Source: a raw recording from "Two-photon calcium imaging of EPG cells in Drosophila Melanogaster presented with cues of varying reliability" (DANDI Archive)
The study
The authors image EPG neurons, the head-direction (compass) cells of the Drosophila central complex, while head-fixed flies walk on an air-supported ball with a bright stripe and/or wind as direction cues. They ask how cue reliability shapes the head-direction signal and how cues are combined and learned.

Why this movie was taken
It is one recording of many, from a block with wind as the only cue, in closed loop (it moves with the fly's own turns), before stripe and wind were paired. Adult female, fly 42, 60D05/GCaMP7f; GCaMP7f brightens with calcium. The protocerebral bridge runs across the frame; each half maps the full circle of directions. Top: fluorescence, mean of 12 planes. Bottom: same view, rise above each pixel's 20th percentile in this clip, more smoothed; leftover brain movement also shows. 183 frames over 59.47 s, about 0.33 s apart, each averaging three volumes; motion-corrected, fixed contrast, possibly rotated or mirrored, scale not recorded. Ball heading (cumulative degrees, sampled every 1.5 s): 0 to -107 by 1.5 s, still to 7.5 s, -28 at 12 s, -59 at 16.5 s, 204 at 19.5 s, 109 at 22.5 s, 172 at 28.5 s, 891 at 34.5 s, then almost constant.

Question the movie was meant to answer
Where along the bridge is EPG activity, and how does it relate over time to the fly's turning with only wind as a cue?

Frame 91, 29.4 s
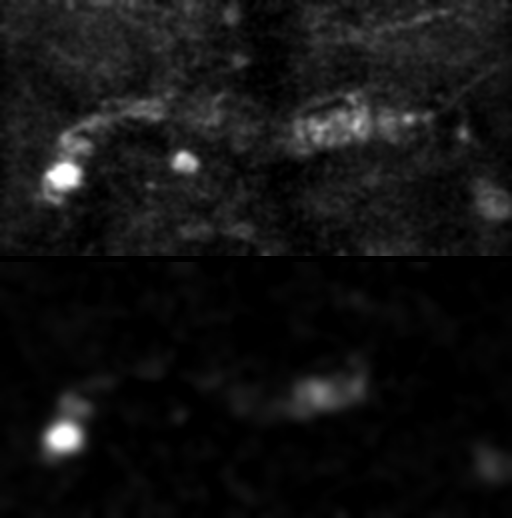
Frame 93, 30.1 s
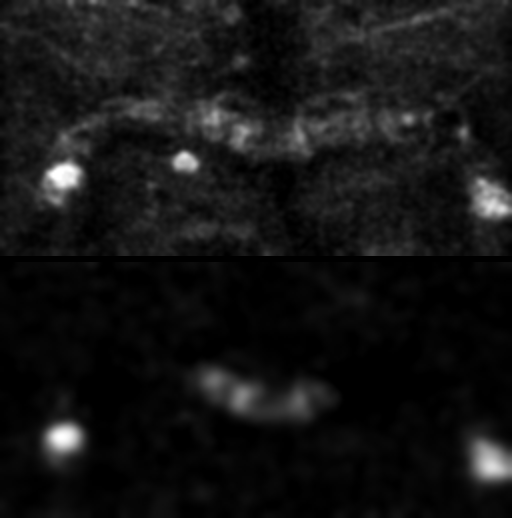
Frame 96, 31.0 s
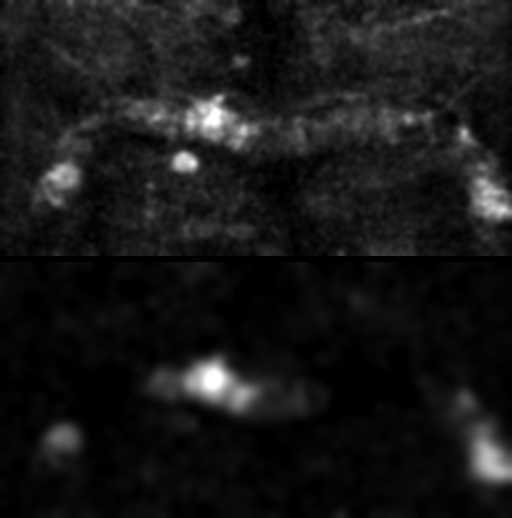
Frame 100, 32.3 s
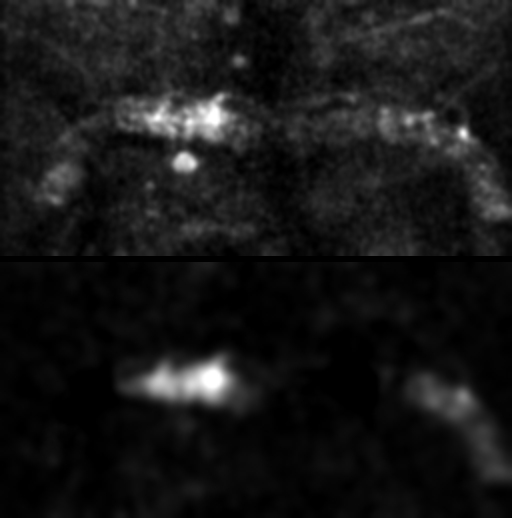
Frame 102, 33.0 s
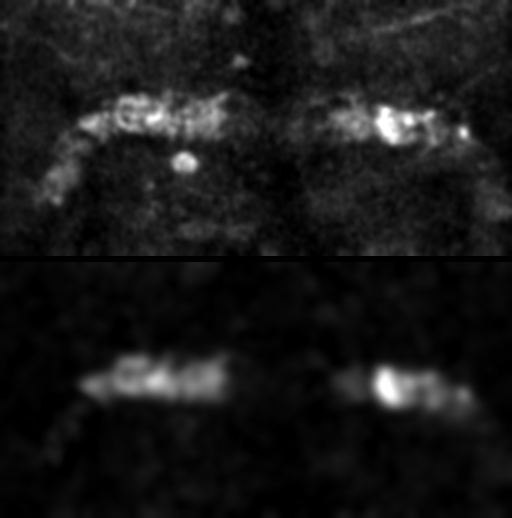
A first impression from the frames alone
The bump's gain is uneven within the large turn, and the total shortfall is close to one whole circuit: possible phase slip against wind rather than steady half gain. Seen: the bump advances about 80° by 30.1 s, about 40° more by 31.0 s, sits still until about 31.7 s, then makes its fastest movement at 33-34 s. Set against the ball record, the share followed is roughly 0.4, 0.2, 0.5 and 1.1 in successive 1.5 s samples. The bump therefore falls about 380° behind in total and then follows at near full size. This does not fit the constant half gain in my summary well. Inference: a self-motion-driven bump weakly pulled by closed-loop wind could lose one whole turn (a phase slip) and then relock, which would also explain why it ends where it began. Calcium lag accounts for part of the final catch-up but not easily for the pause. Bouts of turning hidden between heading samples are the main alternative.

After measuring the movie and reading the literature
Fly compass followed only half a spin
While one fly with only wind as a cue spun two full turns, its brain's compass signal went round about once with a one-second pause; the signal also moved only about half as far as the fly in four of the five other turns of 60 degrees or more, so general under-counting is more likely than a one-turn slip against the wind.

The deciding test, heading at full rate, could not be run, and one of my own tests went partly against my reading. A gain fitted only to the time before the spin (0.60) predicts a shortfall of 291 degrees, where 336 was seen, and misses the path by up to 135 degrees. An exactly constant gain is therefore not shown.

The observation itself is sound. The compass bump appears in both bridge halves, about 292 px apart, and the halves give the same phase. During the 719-degree spin it follows 0.40, 0.22, 0.50 and 1.10 of the ball's rotation in successive samples, stands still from 30.7 to 31.7 s, and moves fastest at 32.7-34.0 s. A simulated bump stepping through eight glomeruli does not pause like this. The shortfall is 374 degrees when the ball stops and settles at 336.

A phase slip is not needed to explain the total. With a 0.3 s lag the gain lies between 0.4 and 0.6 in 5 of 6 turns of 60 degrees or more, spin included (4 of 6 with lags of 0 or 0.6 s). At about half gain, two turns of the fly end about one circuit short. The one other turn over 200 degrees lost 125-182 degrees, not a circuit, and the offset stayed displaced afterwards. That is one turn, so it counts against a slip without closing the matter. Simulated weak wind pulls can give the same total shortfall, but miss the path by 38-48 degrees without refitting. Fitted to the data, the pull is near zero and of the wrong sign, while the same method recovered planted pulls up to 60 degrees per second from favourable starts.

The pause is unsettled. Bouts of turning between heading samples, with gain 0.51 and a calcium-like filter, reproduce it to 7-8 degrees, but with 20 free pieces and peaks near 600 degrees per second. Image motion shows no matching stop. Lower gain at high speed would fit the held-out result, and a published model has bump speed saturating.

Other movies cannot test the slip: only 1 of 5 has multi-turn rotation, with unreliable phase. The same fly with a stripe has gain above 1, so a fixed ball calibration error is unlikely.

Imperfect self-motion gain is known in darkness (PMC5440168). The source passages read score offset variance, not gain. Seen: one fly, one spin, about half gain and a pause. Untested: why.

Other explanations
1. Wind-driven phase slip, then relock (about 10%). For: offset before and after the spin matches (168 vs 165 deg); in simulation a weak pull (5-20 deg/s) at gain 0.52 also gives shortfalls of 346 and 335 deg, so the total alone cannot exclude it. Against: no settling toward one offset after the 263-deg turn; those weak-pull simulations, not refitted, miss the data by 38-48 deg rms and put the early offset at 302 or 178 deg, not 248; fitted to the data the pull is -1.6 deg/s and lowers the error only from 13.4 to 12.1 deg. The same fit recovered planted pulls of 5, 20 and 60 deg/s as 5.3, 20.3 and 57.7 from favourable starting values; at 120 it failed (282). Strong pulls (60, 120) removed the shortfall altogether.
2. Real gain change with speed or place on the ring (about 30%). For: held-out gain 0.60 against 0.48 in the spin, and a published model in which bump speed saturates in fast turns. Full-rate heading would tell.
3. Calcium lag alone (under 10%): straight-line heading plus a filter leaves errors up to 34-36 deg even when fitted to the spin.
4. Hidden extra circuit by aliasing at 0.33 s (under 2%): it would smear the bump, but its contrast is highest around the pause.
5. Ball-tracking fault (about 10%): the nozzle rotates near the ball. The same fly's stripe gain above 1 argues against a fixed calibration error, not a transient fault.
Rivals 2 and 5 can overlap with low gain, so the numbers do not sum to 1.

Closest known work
Nearest: PMC5440168 (opened, passages). EPG bump in darkness tracks turns with drift and low-frequency shifts; it fits slopes of bump change against heading change, and its model's bump speed saturates in fast turns. Same: imperfect self-motion gain. Differs: darkness, not wind. Left as new: only one fly's half gain with a wind cue present, and one pause.
PMC12321575 (opened, passages): same data and cue; offset variability between flies; no gain or slip in the passages read.
PMC9286743 (opened, passages): model; cites fly bump-heading correlations in darkness of 0.3 to 0.95 and impaired integration of slow turns.
PMC11365315 (opened, passages): ring attractor with cue and self-motion at different gains; no slip in the passages returned.
PMC10881393 (opened, passages): closed-loop wind behaviour; no bump gain in wind in the passages read.
PMC4704792 (Seelig and Jayaraman 2015, id from memory): not in the open collection; not read.

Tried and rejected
Image-motion proxy for turning bouts: moderate correlation with turning (|rho| about 0.5) and no clear stop at 30.7-31.7 s; it does not support a pause in turning but is too weak to decide.
Held-out gain fit: predicted the spin only roughly.
Gain-1-plus-wind fit did not converge well (124 deg rms); not used.
Pooled gain of five smaller turns with 0.6 s lag: 0.36, sd 0.39, spoiled by the 31-deg turn.
Phase in flies 35, 47 and 37: large residuals and jumps at low contrast; gain not used.
Three normalisations and left or right half alone give the same time course.
Could processing make it? Averaging three volumes (0.33 s) cannot make a 1 s pause. The 12-plane mean and the cropped right tip do not, because both halves agree. Baseline subtraction does not enter: I used the top panel. The excerpt was chosen for much turning, which favours such spins and leaves only two turns over 200 deg. Heading sampled every 1.5 s could create the uneven gain, and is the main suspect.

